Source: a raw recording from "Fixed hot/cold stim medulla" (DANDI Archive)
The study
The authors image live larval zebrafish by two-photon microscopy while the water flowing past them is warmed and cooled, to ask how neurons of the medulla represent hot and cold.

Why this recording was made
It is one of many. Optical planes through the hindbrain were recorded one after another, each in its own run of the same sequence; this is plane index 12 of fish 85 (6 days old, nac -/-; Elavl3-H2B:GCaMP6s). The indicator sits in neuronal nuclei: each small spot is a nucleus, brighter when its neuron is active. One grey panel, 0-1068 s, 171 frames, each a 6.3 s average, so faster events are blurred. Pixels are 0.893 µm. Smoothed, fixed contrast, no motion or bleaching correction; focus may drift, fine speckle is photon noise, and the view may be rotated or mirrored. The field can include regions beside the medulla. Approximate temperatures: about 24.6 °C at first; 18.3 at 77 s; stepwise up to 33.9 by 214-223 s; near 32.3 until 319 s; near 18 at 411-496 s; 25 at 540-626 s; 32 at 661-733 s; 25.4 at 806 s; 17.8 at 924-970 s; 29 at 1007-1021 s; 25.2 at 1051 s; 29.9 at the end.

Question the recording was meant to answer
Does the brightness of nuclei in this plane change with water temperature, and if so, when and where?

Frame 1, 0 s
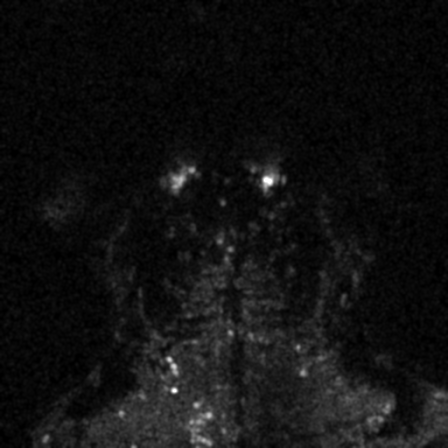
This is the hindbrain of a 6-day-old zebrafish larva, where neurons on either side of the midline turn sensory input into swimming and other motor commands. In other larval zebrafish work, trigeminal sensory neurons detect skin warming and send axons into the hindbrain, where central neurons respond to temperature level, its rate of change, or both, some rising with heat and others with cold. Spikes let calcium in, some reaches the nucleus, and histone-tethered GCaMP6s there brightens and then fades over seconds. The experiment will warm and cool the flowing water to ask which neurons follow it.

At about 24.6 °C, before the first cooling, most neurons are dim, and their nuclei form faint bands flanking the dark midline. A minority stand out: two compact clusters paired across the midline at one end of the visible tissue, a short chain of nuclei on one side, and scattered cells near the opposite end. The paired clusters are probably matching bilateral populations, but their identity and which end is rostral remain uncertain. One frame cannot separate ongoing firing from high indicator expression or resting calcium, so this serves as the baseline for later comparison.

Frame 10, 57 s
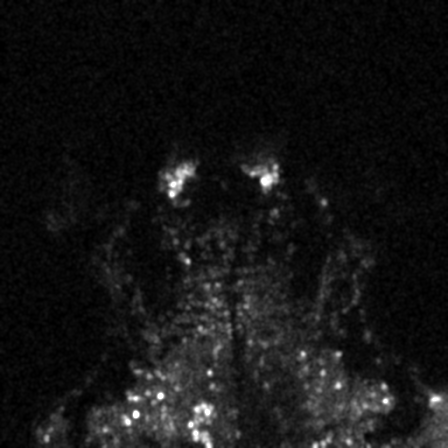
Scattered neurons become active on both sides of the hindbrain as the water cools toward its 18.3 °C low at 77 s. From about 38 s, individual nuclei brighten laterally in the broad end of the tissue. More join by 50 s, and at 57 s nuclei beside the midline in the narrower, banded region rise too, more clearly on one side. Neighbouring nuclei stay dim while the tissue outline holds steady, which favours calcium entry in particular cells over a focus change or a uniform effect of temperature on the indicator.

These neurons are probably driven by cooling, directly through sensory input or through arousal and motor activity it evokes; one cooling cannot separate these. The paired clusters brighten as well, more gradually.

The opening frame is a poor baseline: by 13 s the one-sided chain of nuclei had vanished and surrounding tissue had changed shape, probably because the plane shifted. The frames from 13 to 25 s serve better.

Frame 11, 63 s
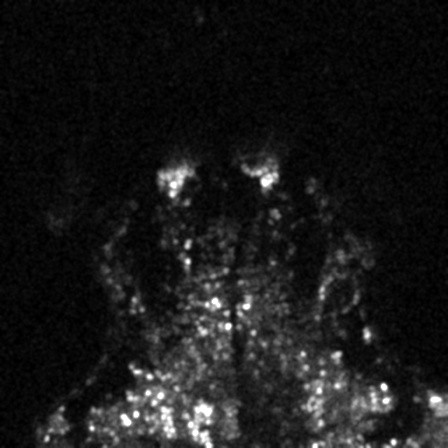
More hindbrain neurons become active as the water nears its 18.3 °C low, and the midline group that was just rising at 57 s is now strongly lit. Nuclei hugging both sides of the midline in the banded region brighten within one 6.3 s frame, still more of them on one side, and additional cells join laterally on both sides of the broad end. The paired clusters barely change, so this is not a general gain in fluorescence. The midline neurons follow the first lateral cells by tens of seconds, which could mean a higher threshold for cold, or motor or arousal circuits engaged as cooling continues. Slow nuclear calcium and indicator kinetics also blur the order.

Nuclei in the strips of tissue beside the hindbrain, including those around an oval outline on one side, light up in the same frame. They are probably neurons too, perhaps of cranial ganglia, and join the same response. The tissue moves by less than 1 µm in the plane between these frames, but a small change in depth remains possible, because a few nuclei distinct at 57 s disappear. Newly visible single cells are therefore weaker evidence than the midline nuclei already present at 57 s.

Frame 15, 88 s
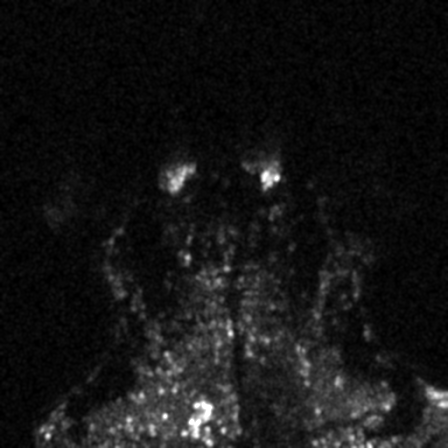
Different hindbrain neurons hold their activity for different times as the water bottoms out near 18.3 °C. The midline nuclei brightest at 63 s dim within one frame, although surrounding nuclei stay in register and the water is still cooling. This weakens the idea that they simply crossed a cold threshold; a brief swim- or arousal-related burst, or a response to cooling rate, fits better. Lateral nuclei in the broad end, including a short row at its edge, instead stay bright to about 82 s, probably following sustained cold or repeated input. By 75 s, other transverse rows beside the midline brighten, mostly on the side that was stronger before.

At 88 s most of these nuclei fade together, with the water already rewarming from its low. Cold-driven firing may be ending, but the paired clusters change shape and nuclei smear, so movement probably contributes. One compact group near the midline in the broad end had brightened by about two thirds between 50 and 75 s and loses only about a fifth by 88 s, while the lateral cells lose more than half. It probably shares the cold response but releases it more slowly.

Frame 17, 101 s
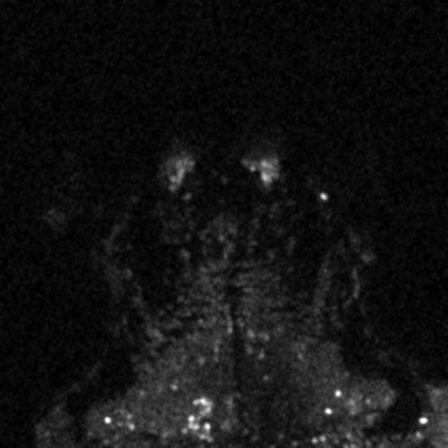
Most neurons lit during cooling keep falling quiet now that the water has passed its cold low and warmed back to about 25 °C. Lateral nuclei in the broad end and those beside the midline dim from 88 to 94 s and are mostly faint by 101 s, while the diffuse tissue glow persists. Since outlines roughly hold, this supports falling nuclear calcium more strongly than the single blurred drop at 88 s did, although the tissue slides about 3 µm along its axis and the midline nuclei lose definition, so some focus change remains likely. Release from cold drive or waning arousal would both fit.

The paired clusters dim too, so they may share this cold-related component. The compact group near the midline loses nearly half its brightness from 88 to 101 s and its individual nuclei thin out, so it follows the same fall with a lag.

Against this decline, a few isolated nuclei brighten: one lateral to the narrow region, faint at 94 s and intense at 101 s, and several in the broad end's flanks. They are candidates for warming-driven cells, but spontaneous firing or drift into the plane could also reveal them; later warming steps will test this.

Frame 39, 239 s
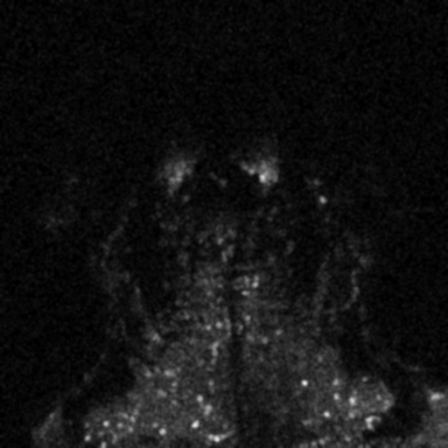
Hindbrain neurons become active twice on the way to the 33.9 °C peak, once in each warming step, and quieten while the water cools between them. At 157 s, near 30 °C, nuclei beside the midline in the middle of the banded rows and groups on both sides of the broad end light up together. The mid-row cells fade by 163 s, while nuclei near the head of the rows and where the rows meet the broad end stay bright to about 176 s. Most are dim at 195 s, with the water back near 28.6 °C. The second step repeats the sequence: a similar flash at 207 s, near 32 °C, then the longer-lasting cells to 232 s, many of them fading by 239 s.

The repeat favours warm drive with two parts: a brief burst, probably tied to swimming, arousal or warming rate, and a longer response that outlasts it. This midline region was also active during cooling, so it does not report cold alone.

The paired clusters shrink and the tissue slides about 3.5 µm along its axis in both steps. A similar slide at 101-107 s, when the water rewarmed only to 25 °C, left the rows quiet, so displacement alone does not create these peaks.

The isolated lateral nucleus proposed as warming-driven comes and goes without following the heat, weakening that idea.

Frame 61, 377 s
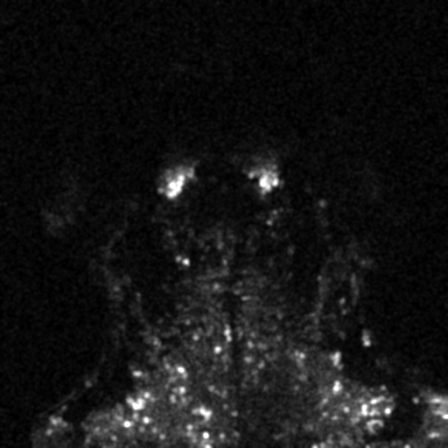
Two groups of hindbrain neurons trade places as the water leaves its warm hold. Neurons in the middle of the banded rows build slowly through the hold near 32 °C: they are faint at 239 s, clearer by about 264-276 s, brighter on both sides by 302-320 s, and peak at 333 s, when the water has cooled only to about 30 °C. They then fade by 358 s and are mostly quiet at 377 s. Because the rise begins about a minute before the cooling, cooling cannot have started it; accumulating heat drive or slowly rising motor or arousal activity fits better. Scattered broad-end neurons also brighten during the hold.

As the rows fade, the paired clusters brighten from 333 s, and lateral broad-end neurons strengthen from about 346-352 s, while the water is still near 27 °C. By 377 s many are strongly active on both sides. This repeats the first cooling's lateral recruitment, and its early start suggests that falling temperature recruits the first cells before the water is cold. Opposite changes in the midline rows argue against a uniform temperature effect on the indicator. The tissue slides about 3.5 µm during the cooling, so newly visible isolated nuclei, including a pair lateral to the rows, may partly reflect focus.

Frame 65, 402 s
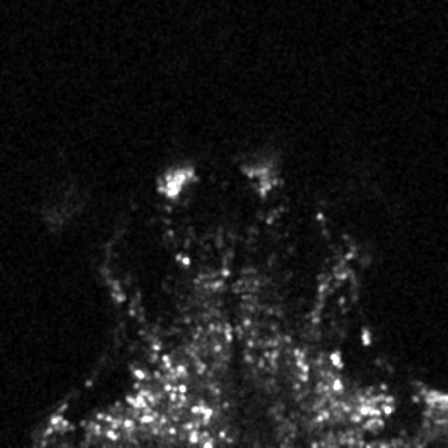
Cold recruitment in the broad end widens and builds as the water nears its roughly 18 °C hold. Lateral neurons already active at 377 s stay bright or strengthen, and more join on both sides frame by frame, including a chain of nuclei midway between the midline and the lateral edge. Many hold their positions while brightening over 25 s, so sustained or accumulating cold drive fits better than a brief movement-linked burst. With temperature still falling, cold level and cooling rate remain inseparable; the coming hold can help distinguish them.

The response is selective: one nucleus beside the midline dims, while another at the head of the banded rows appears at 390 s and stays bright. The rows themselves recover only weakly by 402 s.

Nuclei in the tissue strips beside the hindbrain also brighten step by step on both sides from 390 s, as they did in the first cooling. They are probably cold-recruited neurons, perhaps of cranial ganglia, rather than only outlines coming into focus. The paired clusters diverge, one still brightening while its partner stays dimmer and changes shape, which weakens the case for a shared cold signal. A slight tilt of the plane probably contributes to that divergence.

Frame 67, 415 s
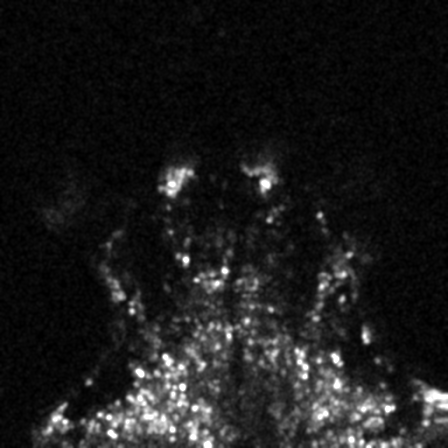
Cold recruitment is still growing as the water reaches its roughly 18 °C hold. Across the broad end far more nuclei strengthen than dim between 402 and 415 s, and the chain midway between the midline and lateral edge remains bright, as do most of its lateral neighbours. Nuclei flanking the midline at the head of the banded rows nearly double by 408 s and strengthen further, more clearly on one side, and the tissue strips beside the hindbrain keep brightening. Growth as the cooling ends fits accumulating cold drive or arousal, with slow nuclear calcium lagging behind firing. The lit territory is too broad to assign to sensory drive alone.

A minority, including a lateral group on one side and a pair nearer the midline on the other, hold to 408 s and then dim. These cells may adapt or follow cooling rate, but only a few seconds of hold have passed, and softer nuclei at 415 s suggest a slight focus change.

The dimmer paired cluster gains one intense spot at 415 s while its partner fades slightly. The divergence seen at 402 s was thus at least partly transient, so it says little against a shared cold signal.

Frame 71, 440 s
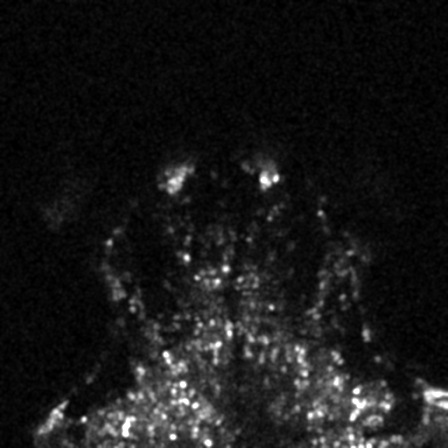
Cold-driven activity in the broad end thins unevenly while the water holds near 18 °C, so temperature level alone does not set these neurons' firing. Many lateral cells stay bright or strengthen at 421 s, then dim from 427 s. The chain midway between midline and lateral edge lasts longer, softening mainly by 440 s, as expected if cells adapt at different rates. Others buck the trend: a far-lateral group on one side brightens by 433 s and stays bright.

In the banded rows, cells on both sides of the midline flare at 421 s and fade by 427 s. With no comparable temperature step, this again suggests a brief motor or arousal event. The small groups at the head of the rows persist but weaken.

From 427 s, a compact group beside the midline where the rows meet the broad end brightens and holds. However, the dark midline zone widens, lateral outlines fade and the paired clusters change shape, so a plane shift probably contributes to both gains and losses.

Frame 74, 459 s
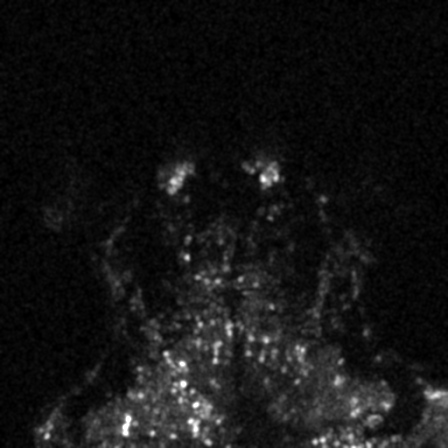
Most cold-recruited hindbrain neurons keep quieting while the water stays near 18 °C, further evidence that steady cold does not hold their firing at its initial level. In the broad end, many nuclei fade stepwise from 440 to 459 s, most strongly on one side. The far-lateral group that rose late also dims there, so it was delayed rather than sustained. On the other side, several nuclei between the midline and lateral edge stay bright in place, and a few strengthen by 459 s; these remain the best candidates for tonic cold signalling.

The bright nucleus at the head of the banded rows fades progressively, while the compact group where the rows meet the broad end persists, only weaker. Gradual loss at fixed positions fits adaptation or waning arousal, with slow calcium clearance stretching the decline. However, one paired cluster and the tissue edge on the more dimmed side change shape, so a slight tilt probably exaggerates the left-right difference.

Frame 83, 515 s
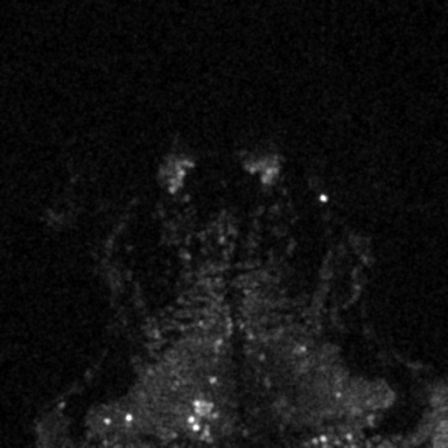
Many of the cold-recruited neurons that were still active fall quiet together once the roughly 18 °C hold ends at about 496 s and the water rewarms. Several broad-end nuclei on both sides remain bright through 503 s, then most are faint by 515 s, when the water has reached only about 21 °C, while the diffuse tissue glow and main outlines persist. This shared drop strengthens the case for sustained cold drive in those cells, with slow nuclear calcium clearance probably delaying the visible fall. Waning arousal remains possible.

Other neurons had already declined in steady cold. The groups beside the midline where the rows meet the broad end fade from 465 to 496 s, consistent with adaptation, although row edges and lateral outlines change enough that drift probably contributes.

The compact near-midline group instead stays bright through the late hold while most of its neighbours decline, and starts to dim by 515 s. After the first cold period it also dimmed on rewarming. It is therefore the best candidate here for a lasting signal of cold level. An isolated nucleus lateral to one paired cluster brightens by 477 s and persists, so rewarming did not start it. The paired clusters had already dimmed in steady cold and lose only a little more now, which fits sensitivity to cooling better than a cold-level signal, though their shapes also change.

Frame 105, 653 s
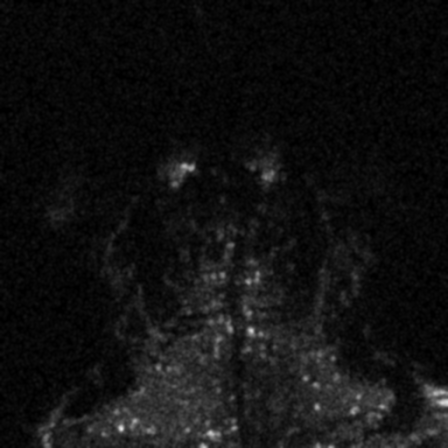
Neurons beside the midline become active together on both sides as the water leaves its 25 °C hold and warms toward 32 °C. At 641 s, near 28 °C, mid-row nuclei and groups on both sides of the broad end flash together, the row response strengthens at 647 s, and by 653 s nuclei near the head of the rows and where they meet the broad end remain bright. Both earlier warming steps ran through the same brief-then-longer sequence, which favours a warm-driven response, directly or through swimming or arousal. The rewarming from 18 to 25 °C had left the rows quiet, so warming alone is not enough; temperatures above about 25 °C seem to matter.

At steady 25 °C the rows are mostly quiet, except for a one-frame flare at 553 s that also involves broad-end cells, as expected of spontaneous motor or arousal activity. Broad-end neurons otherwise fire sparsely, with changing membership. The compact near-midline group fades mainly during the rewarming and is lost by 584 s, although it was bright near 25 °C at the start, so earlier temperature history or focus also matters.

At 653 s the paired clusters shrink, the isolated nucleus disappears and the tissue has slid about 3.5 µm. A similar slide at 528-534 s left the rows nearly silent, so displacement alone does not explain the row response, though some newly bright cells may have entered focus.

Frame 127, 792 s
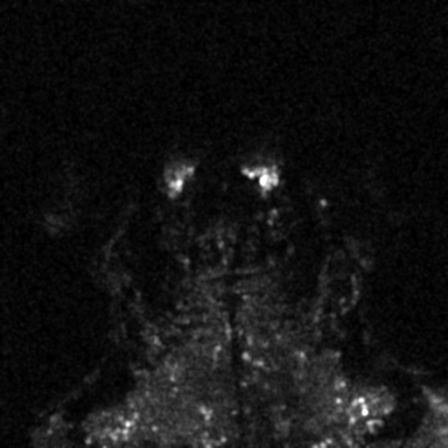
Midline neurons differ in how long they respond to this warming. Groups near the head of the banded rows strengthen to 678 s, then most are lost by 697 s although the water stays near 32 °C until about 733 s. That fits adaptation, sensitivity to warming rate, or a swim- or arousal-related episode better than a steady heat signal. However, the isolated nucleus beside one paired cluster reappears as the rows fade, so the plane probably shifted back and exaggerated the loss. Nuclei where the rows meet the broad end stay faintly active to 735 s, and a short row of nuclei on one side of the broad end stays visible from 678 to 735 s and fades by about 754 s, so both are candidates for sustained warm drive.

As the water cools toward 25 °C, the paired clusters brighten from 748 s to 792 s, and lateral broad-end groups strengthen from about 741 s, with far-lateral nuclei intense on both sides by 792 s. The water is still well above 18 °C, so falling temperature may be enough to recruit them, without absolute cold. Cluster shapes also change and the tissue slides by 2-3 µm, leaving some focus contribution possible.

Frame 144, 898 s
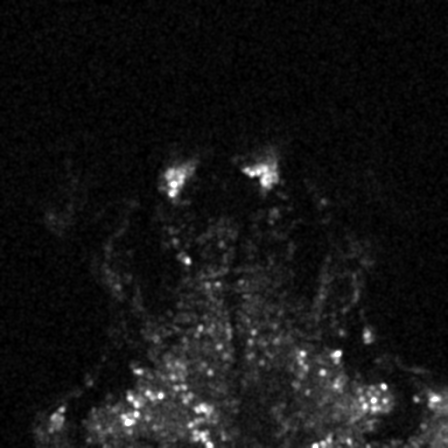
Cooling recruits the broad-end neurons twice, with a quiet spell between. The lateral groups are still bright at 810 s, when the water has come down to about 25 °C, but are nearly silent on both sides by 829 to 861 s, while it drifts only from about 25 to 24 °C. Their firing therefore follows falling temperature and then subsides. As the water heads for its 17.8 °C low, they relight on both sides by 880 s and by 898 s recruitment is far wider, reaching cells midway to the midline, the flanks of the rows and tissue beside the hindbrain.

This third deep cooling repeats the earlier lateral response, so cold-related drive there is now well supported. The wider spread suggests that colder water or arousal adds further cells. The paired clusters dim and rebrighten in step, fitting sensitivity to cooling.

The compact near-midline group, missing during the warm hold, reappears as the water cools: it gains most of its brightness from 792 to 810 s, then stays lit through the lull. A response to temperature level rather than its rate would fit, although focus may also have brought it back. Main outlines largely hold, though some newly sharp nuclei at 898 s may reflect a slight focus shift.

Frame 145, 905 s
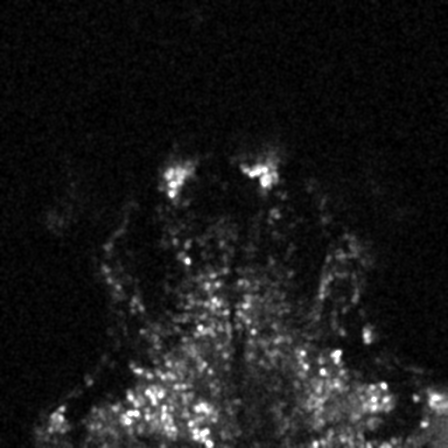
Neurons beside the midline now join the cooling response, while the water, near 20 °C, is still falling toward its 17.8 °C low. Within one 6.3 s frame, nuclei in the banded rows brighten on both sides, with more of them on the side that also led in the first cooling. The lateral broad-end cells had already relit by 880 s, so the first cooling's order, lateral cells first and midline rows tens of seconds later, repeats, and so does much of the pattern of newly lit cells. That fits midline motor or arousal circuits engaged as cold drive builds, or cells with a higher cold threshold; how long they stay lit may help separate these.

In the broad end, most active nuclei persist and more brighten between midline and lateral edge, mainly on one side.

Nuclei around the oval outline beside the hindbrain, possibly the ear, and in the tissue strip on the other side brighten in the same frame, as they did at 63 s. With almost no movement in the plane, they are probably neurons sharing the response, perhaps of cranial ganglia, though a small change in depth cannot be ruled out. Row nuclei that were already faintly visible brighten in place, and the paired clusters change little, which favours real firing.

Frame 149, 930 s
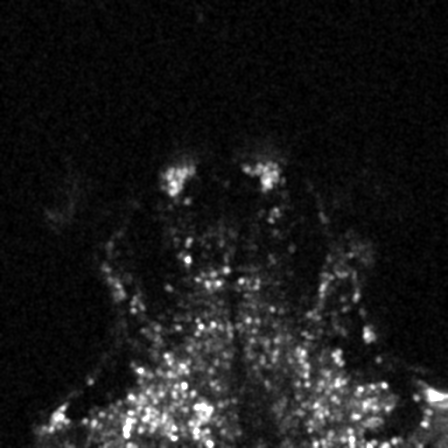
Cold recruitment deepens in the broad end as the water reaches its roughly 17.8 °C low, while the midline rows sort into brief and more lasting groups. In the broad end, many more nuclei become distinct on both sides through 924 and 930 s, extending inward from the lateral groups. This is probably accumulating cold drive, with slow nuclear calcium adding to the build-up.

Nuclei flanking the midline in the middle of the rows stay bright to 911 s, then fade by 917 s, before the low is reached. A mirrored transverse band near the head of the rows strengthens and persists, as does a smaller group farther toward the broad end, mainly on one side. The first cooling showed a similar handover between rows, so it probably reflects distinct populations: transient cells responding to cooling rate or a motor event, and longer-lasting ones held by cold or arousal.

The paired clusters dim slightly and change shape, and nuclei look crisper, so a plane shift probably exaggerates both the handover and the wider recruitment.

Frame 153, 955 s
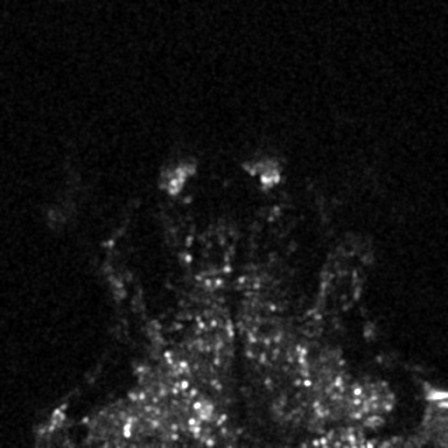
Most cold-recruited neurons are quieting while the water holds near 17.8 °C, repeating the decline seen in the earlier cold hold and strengthening the case for adaptation to steady cold. In the broad end, crowded lateral nuclei dim stepwise on both sides from 936 to 955 s. A minority outlast them: a chain between midline and lateral edge on one side, and several nuclei at similar depth on the other, remain bright in place. These are again among the best candidates for tonic cold signalling, though slow calcium clearance could prolong their signal.

The mirrored band near the head of the rows fades gradually but stays visible, so it outlasts the brief midline group without holding its peak. Against the trend, a few nuclei hugging the midline where the rows meet the broad end become more distinct.

The nuclei in tissue beside the hindbrain dim along with the hindbrain cells, as expected if they share the cold drive. The compact near-midline group fades gradually, losing about a quarter from 930 to 955 s while the lateral cells lose roughly half, so it again holds its response better. A small plane shift is still possible and may exaggerate single losses.

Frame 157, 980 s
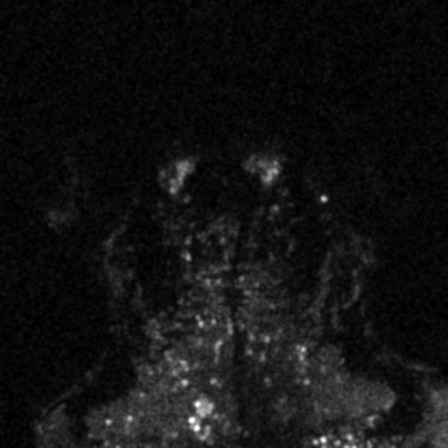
The broad-end neurons still firing late in the cold hold fall quiet as the water leaves about 17.8 °C near 970 s and starts to rewarm. Far-lateral nuclei on one side stay bright to 967 s, with one pair even strengthening, then mostly fade by 974 s and merge into a uniform glow by 980 s. The chain between midline and lateral edge fades more slowly and is still partly visible. The water has warmed only to about 19.4 °C, so the onset of warming seems enough to end the drive; the earlier hold also ended in a shared fall. Slow calcium clearance or residual input outlasts it in some cells. The band near the head of the rows also fades.

The compact near-midline group stays bright while the water is still cold and is only starting to dim, consistent with a slow signal of cold level. The paired clusters dim on both sides, continuing a decline that began during the steady cold.

The isolated nucleus beside one cluster appears at 974 s and is intense by 980 s. It also brightened around the first rewarming, but its earlier losses coincided with plane shifts. The tissue begins to slide along its axis here too, so drift probably exaggerates the decline.

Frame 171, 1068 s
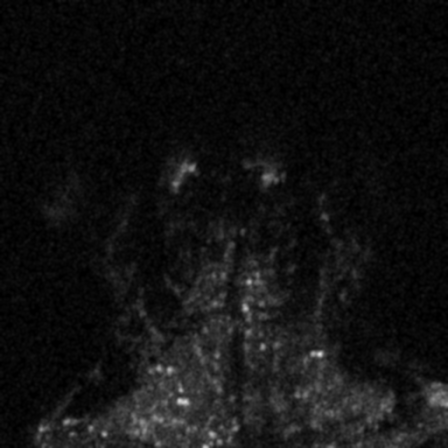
Neurons in the banded rows respond to both closing warm steps, first in a brief burst and then in longer-lasting cells. The rows are quiet at 993 s. At 999 s, near 26 °C, mid-row nuclei on both sides and groups in the broad end light up together; the rows are widely lit at 1005 s and most are dark by 1011 s, although the water is near 29 °C. A small pair near the head of the rows then stays bright through 1024 s, with fainter mirrored partners, and is nearly quiet at 1055 s, near 25 °C. At 1068 s, near 29.9 °C, nuclei at the same place brighten again, joined by others along the midline. The 999 s burst closely resembles those of the earlier warming steps, strengthening the case for a warm-driven response. Heat level, warming rate or evoked swimming could drive it.

The broad end activates changing sets of scattered neurons, including strong lateral groups at 993 s, so rewarming does not simply silence it. The compact near-midline group fades from 986 s and is gone by 1011 s, as expected of cells held on by cold. It stays lost at 1055 s, though it was lit earlier near 25 °C, so history or focus also matters.

The isolated nucleus beside one cluster persists to 1055 s through heating and cooling, so it does not track temperature. The tissue slides by 5-6 µm around 1005 s, and at 1068 s nuclei appear doubled, so movement probably exaggerates part of this recruitment.

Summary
In the larval hindbrain, thermosensory input probably drives neurons that inform swimming and arousal circuits; here, firing appears as nuclear GCaMP6s brightening. Cooling repeatedly recruited lateral broad-end neurons on both sides (from 38 s, 346 s, 741 s and 880 s), sometimes while the water was still near 27 °C. Nuclei beside the hindbrain joined in the three deep coolings. In the long cold holds the response peaked near the start (about 421 and 924-930 s) and then declined, which fits adaptation. A minority lasted until rewarming, which fits sustained cold drive. Neurons beside the midline in the banded rows followed the lateral cells by tens of seconds in the first and last deep coolings (63 and 905 s). They also burst as the water warmed to roughly 26-32 °C (157, 207, 641-647 and 999-1005 s), after which other row cells stayed active for longer, and they built up slowly through the 32 °C hold to 333 s. Rewarming from 18 to 25 °C left them quiet. Brief flares without a matching temperature step (421 and 553 s) suggest motor or arousal input. The paired clusters brightened with cooling and faded in steady cold. The tissue slid along its axis with warming and cooling, so plane shifts exaggerated several transitions.

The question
Yes, within limits. Nuclear brightness changes with temperature, most convincingly in the lateral broad end during cooling. Activity there is high at 57-82, 377-427 and 898-942 s, low at 829-861 s near 24-25 °C, and falls after both long cold holds. Warm responses are weaker but repeat: the same cells in the rows and broad end light up in each warming above about 25 °C, and not when similar tissue displacement accompanied rewarming to 25 °C. The neighbouring plane of this fish shows the same main cold responses and several of the same warm bursts. These regions also respond to cooling, so they are not simple heat sensors. Unmeasured swimming and incompletely controlled depth leave temperature level, rate and behaviour only partly separated.

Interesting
1. The midline rows fired brief bursts in both directions of temperature change, but the cells lit at 63 and 905 s resemble each other more than they resemble the warming bursts. Cold and heat may recruit partly different motor or arousal ensembles. Confidence is moderate, because plane shifts accompanied the warming bursts. Recording tail movement or fictive swimming in paralysed fish, with motion correction, would test this.

2. A compact group near the midline brightened with cooling, lasted through the long cold hold while its neighbours declined, and dimmed on rewarming. It could be a lasting signal of cold level. Confidence is moderate: its brightness near 25 °C differed between the start and later holds, so history or focus also matters. Stepping to several cold levels, with volumetric imaging and an activity-independent nuclear marker, would test this.

3. The paired clusters brightened while the water cooled and faded before it rewarmed. This could be bilateral signalling of cooling rate, or the effect of tissue sliding with temperature. Confidence is low. Atlas registration, a calcium-insensitive nuclear fluorophore and blocking trigeminal input would distinguish these.

